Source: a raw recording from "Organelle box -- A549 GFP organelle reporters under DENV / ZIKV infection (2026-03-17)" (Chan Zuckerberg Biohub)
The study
Live human lung adenocarcinoma A549 cells, each well carrying one GFP-tagged organelle marker, were imaged every 6 h on a spinning-disk confocal with Dengue virus, with Zika virus or uninfected (two control wells). The collection allows organelles and cell shape to be compared across these conditions.

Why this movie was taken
It is one of 8 Zika fields (well D1) with this marker; there are also 9 Dengue and 18 uninfected fields. It was not chosen for what it shows. Left panel: GFP-tagged NPM1, a nucleolus marker, as a maximum projection that may not span the whole cell depth, with gamma 0.7; the brightest parts can saturate. Right panel: the same field in label-free phase reconstructed from brightfield, one plane. Five frames at 0, 6, 12, 18 and 24 h after the first frame; 0.353 µm per pixel. Filming began a few hours after virus was added; exact delay and dose are not given. No channel shows which cells are infected. Cells can move, divide or detach unseen between frames. Bleaching, drift and focus are uncorrected.

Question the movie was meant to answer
In a well given Zika virus, do the NPM1 signal, the nuclei, and cell shape or number change over 24 h, and if so, how and in which cells?

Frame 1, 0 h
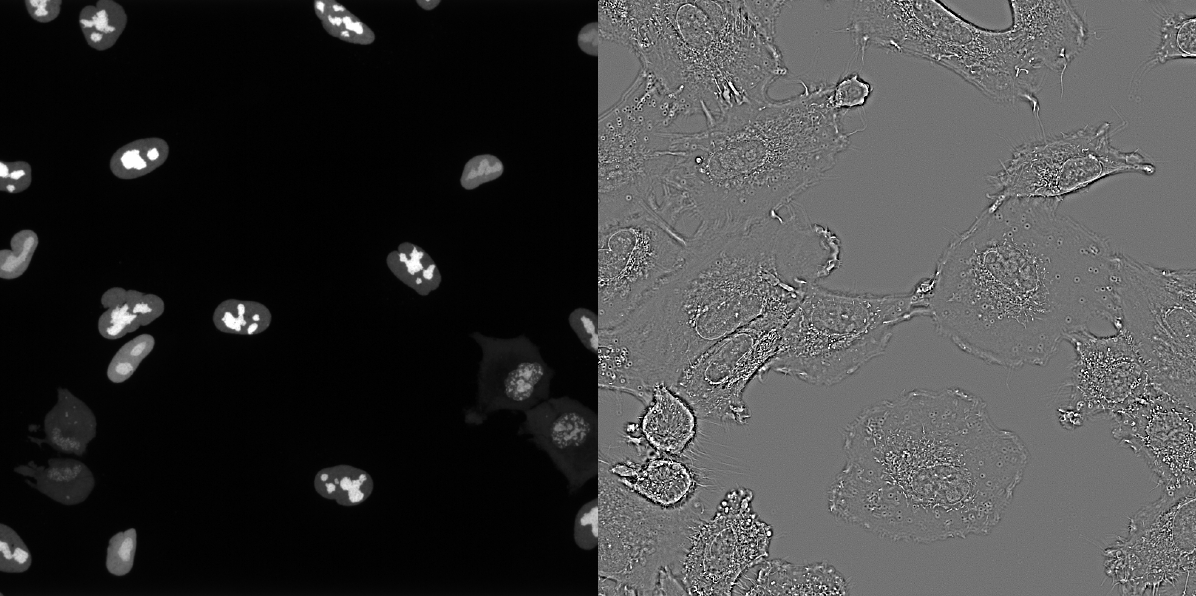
These A549 cells carry GFP-tagged NPM1, an abundant protein of the nucleolus's outer granular component, where ribosomal subunits are assembled. NPM1 condenses with ribosomal proteins and rRNA but exchanges with the nucleoplasm, so its distribution reports nucleolar organisation. Zika replicates on ER membranes in the cytoplasm, yet flavivirus capsid proteins reach nucleoli in other studies. The experiment asks whether exposure alters nucleoli, nuclei or cell shape and number.

A few hours after virus addition, most cells are in interphase, well spread with ruffled edges, and hold NPM1 in one to several irregular nucleoli against a weak nucleoplasmic pool. Some nuclei, including the elongated one beside a multilobed nucleus, have less contrast, with dimmer nucleoli and a stronger nucleoplasmic pool. This could reflect expression differences, cell-cycle state or nucleolar stress.

Two neighbouring pairs have probably just divided: NPM1 fills their cytoplasm and their nuclei lack large nucleoli. One pair is still rounded with faint nuclei; the other has flattened and its nuclei are packed with small NPM1 foci, as expected when nucleoli reassemble after mitosis. The population was therefore recently proliferating. Nothing yet identifies infected cells, and this variation is the baseline for later changes.

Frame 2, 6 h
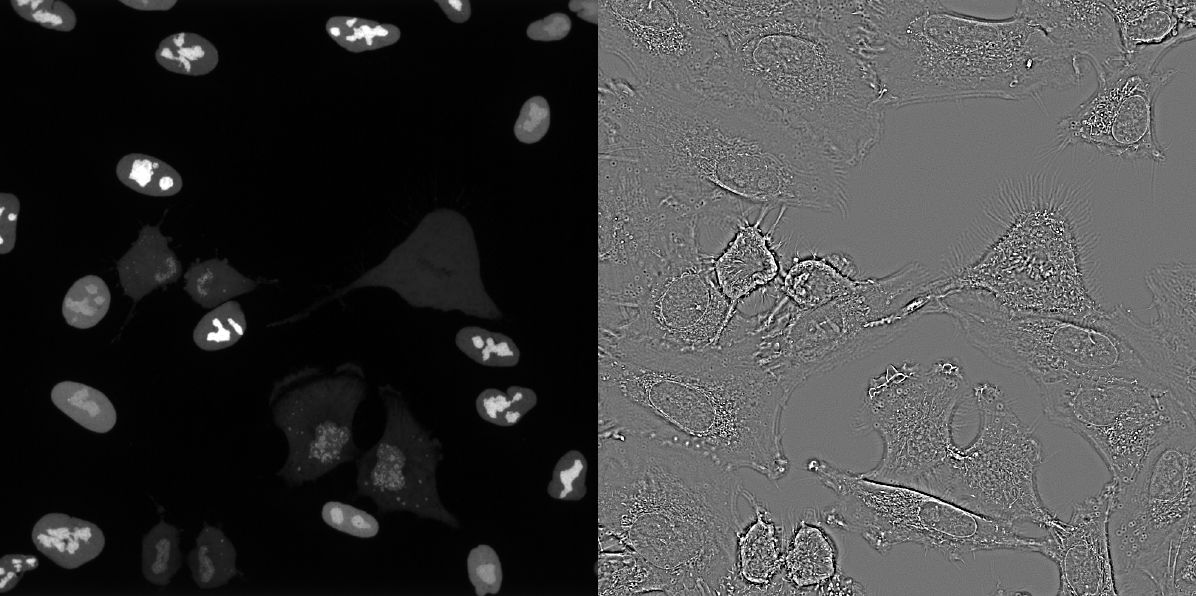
The population is still dividing about 6 h into imaging, so exposure to Zika has not visibly blocked mitosis. Three neighbouring pairs now look like new daughters, with NPM1 spread through their cytoplasm and only small foci in their nuclei. These are probably prenucleolar bodies that have yet to fuse, while the scattered cytoplasmic dots resemble the nucleolus-derived foci described after mitosis in other cells. One flattened pair lies where a large spread cell sat at 0 h, which may have been its mother.

A triangular cell has lost its nuclear boundary and nucleoli, and NPM1 fills it to the edges apart from a faint darker streak. It is probably in mitosis after nuclear envelope breakdown, with the streak marking chromosomes and the fringe of fibres left as it retracts.

The earlier daughters no longer show that early pattern, so they have probably rebuilt nucleoli, though six-hour gaps prevent secure tracking. Low-contrast nuclei persist among strongly nucleolar ones. About five more cells are in view, through division or migration, with no obvious death.

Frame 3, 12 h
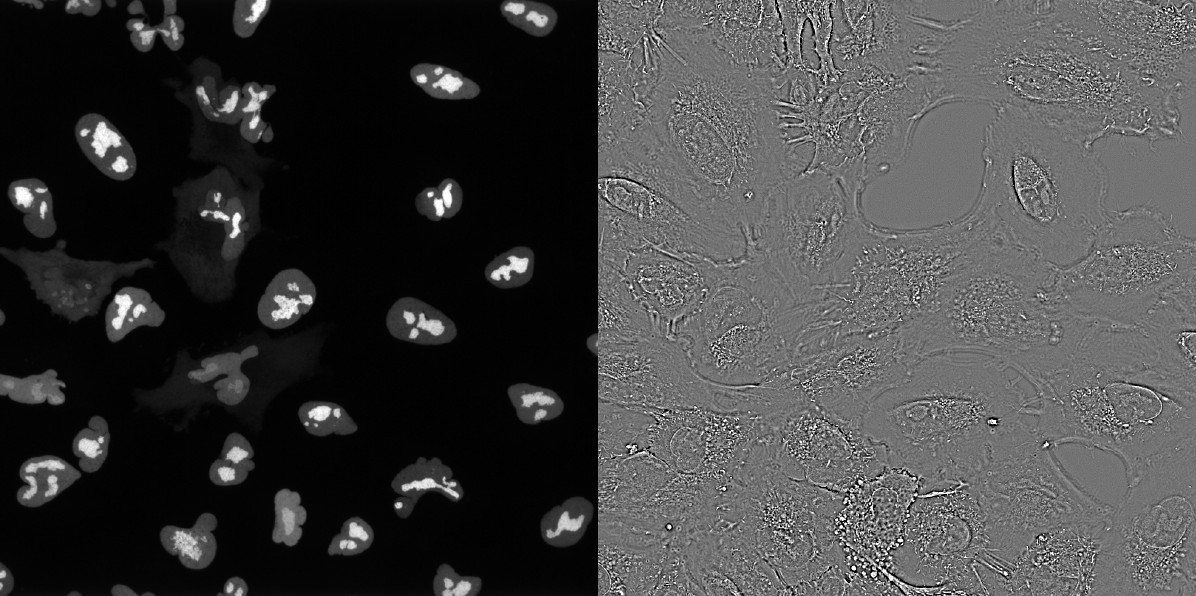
Between 6 and 12 h, nuclear shape changed across much of this population: smooth ovals have given way to notched, lobed or scalloped nuclei, most of them in one half of the field, while several smooth nuclei remain. Most nuclei keep compact, strongly NPM1-positive nucleoli, so the envelope is deforming without general nucleolar dispersal. In other human cells, Zika gathers the ER into a compartment beside the nucleus and bends the nucleus into a bean (PMC8699624), and in A549 cells its replication sites also cluster on one side (PMC13288479), which would fit. Crowding or faulty mitosis could also contribute, and no channel marks infection.

Three or so cells combine cytoplasmic NPM1 with misshapen nuclei that already contain sizeable nucleoli, probably late in mitotic exit, although a leaky envelope is possible. A fourth, angular cell seems to be at an earlier step: a cluster of faint rounded lobes, barely brighter than its NPM1-filled cytoplasm, holds only small foci. Its nucleus is probably reassembling in pieces, so some lobed nuclei may form at mitotic exit rather than by the denting of a finished nucleus.

One granular cell, bordered by vesicles or blebs, holds a scalloped nucleus. This suggests stress, but similar granular cells occur in uninfected wells. Cell number has risen, with no clear death.

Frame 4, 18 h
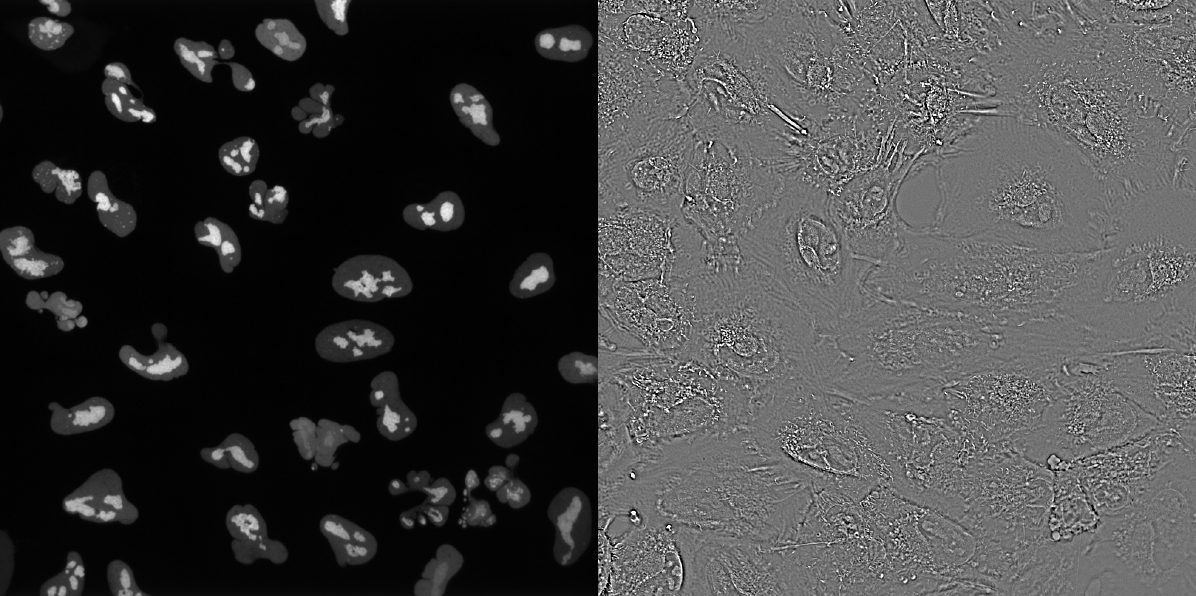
Nuclear deformation has deepened and spread between 12 and 18 h. Most nuclei are now bent, constricted or lobed, including on the side where smooth ovals dominated, and several have split into clusters of rounded lobes. Strongly concave outlines rose from about a quarter to about half of the nuclei. One crescent nucleus carries a stalked bud, and another is drawn into a thin bridge. Expanding perinuclear replication membranes could produce such concave nuclei in Zika infection, but buds and bridges could also follow faulty chromosome segregation. A few large smooth nuclei remain, so the response is uneven.

Nucleoli largely persist, squeezed along the curved nuclear bodies, while many buds contain only nucleoplasmic NPM1. Some lobed nuclei also hold fine extra foci, from either incomplete nucleolar fusion or stress.

The conspicuous cells with cytoplasmic NPM1 are gone, favouring temporary mitotic release over lasting leakage, though they cannot be traced. One faint example remains, with a rounded nucleus holding several foci, as expected of a daughter nearing the end of nucleolar reassembly. Obvious new daughters are therefore scarce, perhaps because division has slowed or because six-hour sampling missed them. A compact, granular cell contains a nucleus broken into speckled pieces, next to other fragmented nuclei, suggesting local injury or early death, yet cell number has not fallen.

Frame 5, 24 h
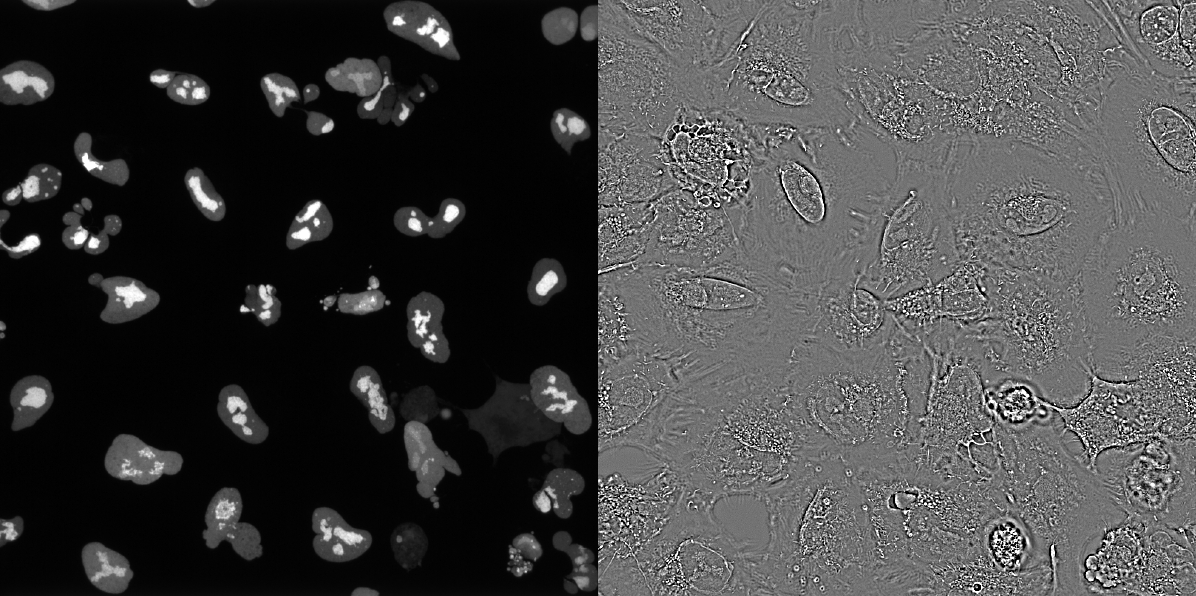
Cell injury has become overt between 18 and 24 h, on top of persistent nuclear deformation. Two shrunken, granular cells now hold only faint, diffuse NPM1, one with a single small residual dot, so they are probably dying or dead. A vesicle-bordered cell nearby has a nucleus broken into speckled fragments, and a retracted cell elsewhere has a main nucleus fringed with small micronucleus-like bodies. Another, vacuolated cell surrounds a crescent nucleus whose nucleolus is intact. Zika causes ER-derived vacuolation and death in other cells (PMC6971992), which would fit, although infection is unmarked here.

Many nuclei remain bent, budded or lobed. The bridged nucleus of 18 h is recognisable with its two buds and thin thread, so a bridge can last about six hours without breaking or killing the cell. A rosette beside it has probably opened into spread lobes. Another nucleus forms a ring of lobes joined by fine threads around an empty centre, as expected if a perinuclear mass pushed inward, though faulty mitosis could leave similar lobes. Most nuclei retain compact nucleoli; a few have reticulated or low-contrast ones, so nucleolar disruption remains selective.

An angular, retracted cell is filled with NPM1 around a darker central patch, with a bright nucleolar remnant nearby. It is probably in early mitosis, since uninfected A549 cells show the same form, so division seems to continue among the injured cells. Cell number is roughly unchanged, and smooth nuclei persist.

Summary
NPM1 condenses in the nucleolus's granular component, where ribosomal subunits assemble, disperses when the cell divides, and returns as daughters rebuild nucleoli. At 0 and 6 h, this A549 population was sparse and proliferating. Most nuclei were smooth ovals with compact nucleoli, although a few were already lobed or bent, and probable new daughters had cytoplasmic NPM1 and small nuclear foci. By 12 h the cells were more crowded and many nuclei were notched or scalloped; one probable post-mitotic nucleus was re-forming as a cluster of lobes. By 18 h most were bent, budded or split into lobes, and obvious new daughters were scarce. At 24 h deformation persisted, with a vacuolated cell, fragmented nuclei and two shrunken, probably dying cells, yet one cell was probably entering mitosis. Nucleoli mostly stayed compact inside the deformed nuclei, so nuclear shape failed more widely than nucleolar organisation. In other human cells, Zika's perinuclear ER compartment is established in most infected cells by 24 h and makes the nucleus concave (PMC8699624). That fits the timing, but faulty mitosis remains an alternative for the lobes and bridges.

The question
Partly answered. Nuclear shape changed most clearly, from mainly smooth at 0–6 h to widely deformed at 12–24 h, though some smooth nuclei remained. In this and another field of the Zika well, strongly concave nuclei made up about half at 18–24 h, against about a quarter in three uninfected fields from two wells. A crowded uninfected field kept mostly smooth nuclei, so crowding alone is unlikely to explain it. A Dengue field rose later, to about 40% at 24 h. NPM1 localisation changed selectively: transient cytoplasmic signal in probable mitotic or post-mitotic cells, extra foci in some lobed nuclei, and faint, diffuse signal in two dying cells at 24 h. Low-contrast nuclei, granular cells and NPM1-filled angular cells also occur without virus, so they are not evidence of infection. Cell number rose until about 18 h, then roughly held; uninfected fields also grew. The difference points to the virus, but infected cells are unmarked, most cells cannot be followed, and one Zika well cannot exclude a well effect.

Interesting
1. Nuclei form rings and crescents around empty centres (18–24 h), perhaps because a perinuclear viral compartment pushes inward. Moderately confident of the geometry, less of the cause. Test: label ER, viral NS3, lamin and DNA, and see whether a replication inhibitor restores smooth nuclei.

2. At 12 h, cells with cytoplasmic NPM1 already have lobed nuclei, and one is a faint cluster of lobes with only small foci. Nuclei may reassemble misshapen around a perinuclear mass after mitosis, or divide faultily. Uninfected cells can also leave mitosis with several nuclear bodies, so this is not virus-specific. Low confidence. Test: image every few minutes with histone and NLS reporters and a BAF rupture marker, with and without a cell-cycle block.

3. One nucleus kept its two buds and thin bridge from 18 to 24 h, matched by its shape and neighbours. Such bridges are therefore not just a passing stage of division, and the cell tolerates them. Fairly confident of the match, undecided on origin. Test: stain DNA and lamin to ask whether the threads contain chromatin, and film their formation.

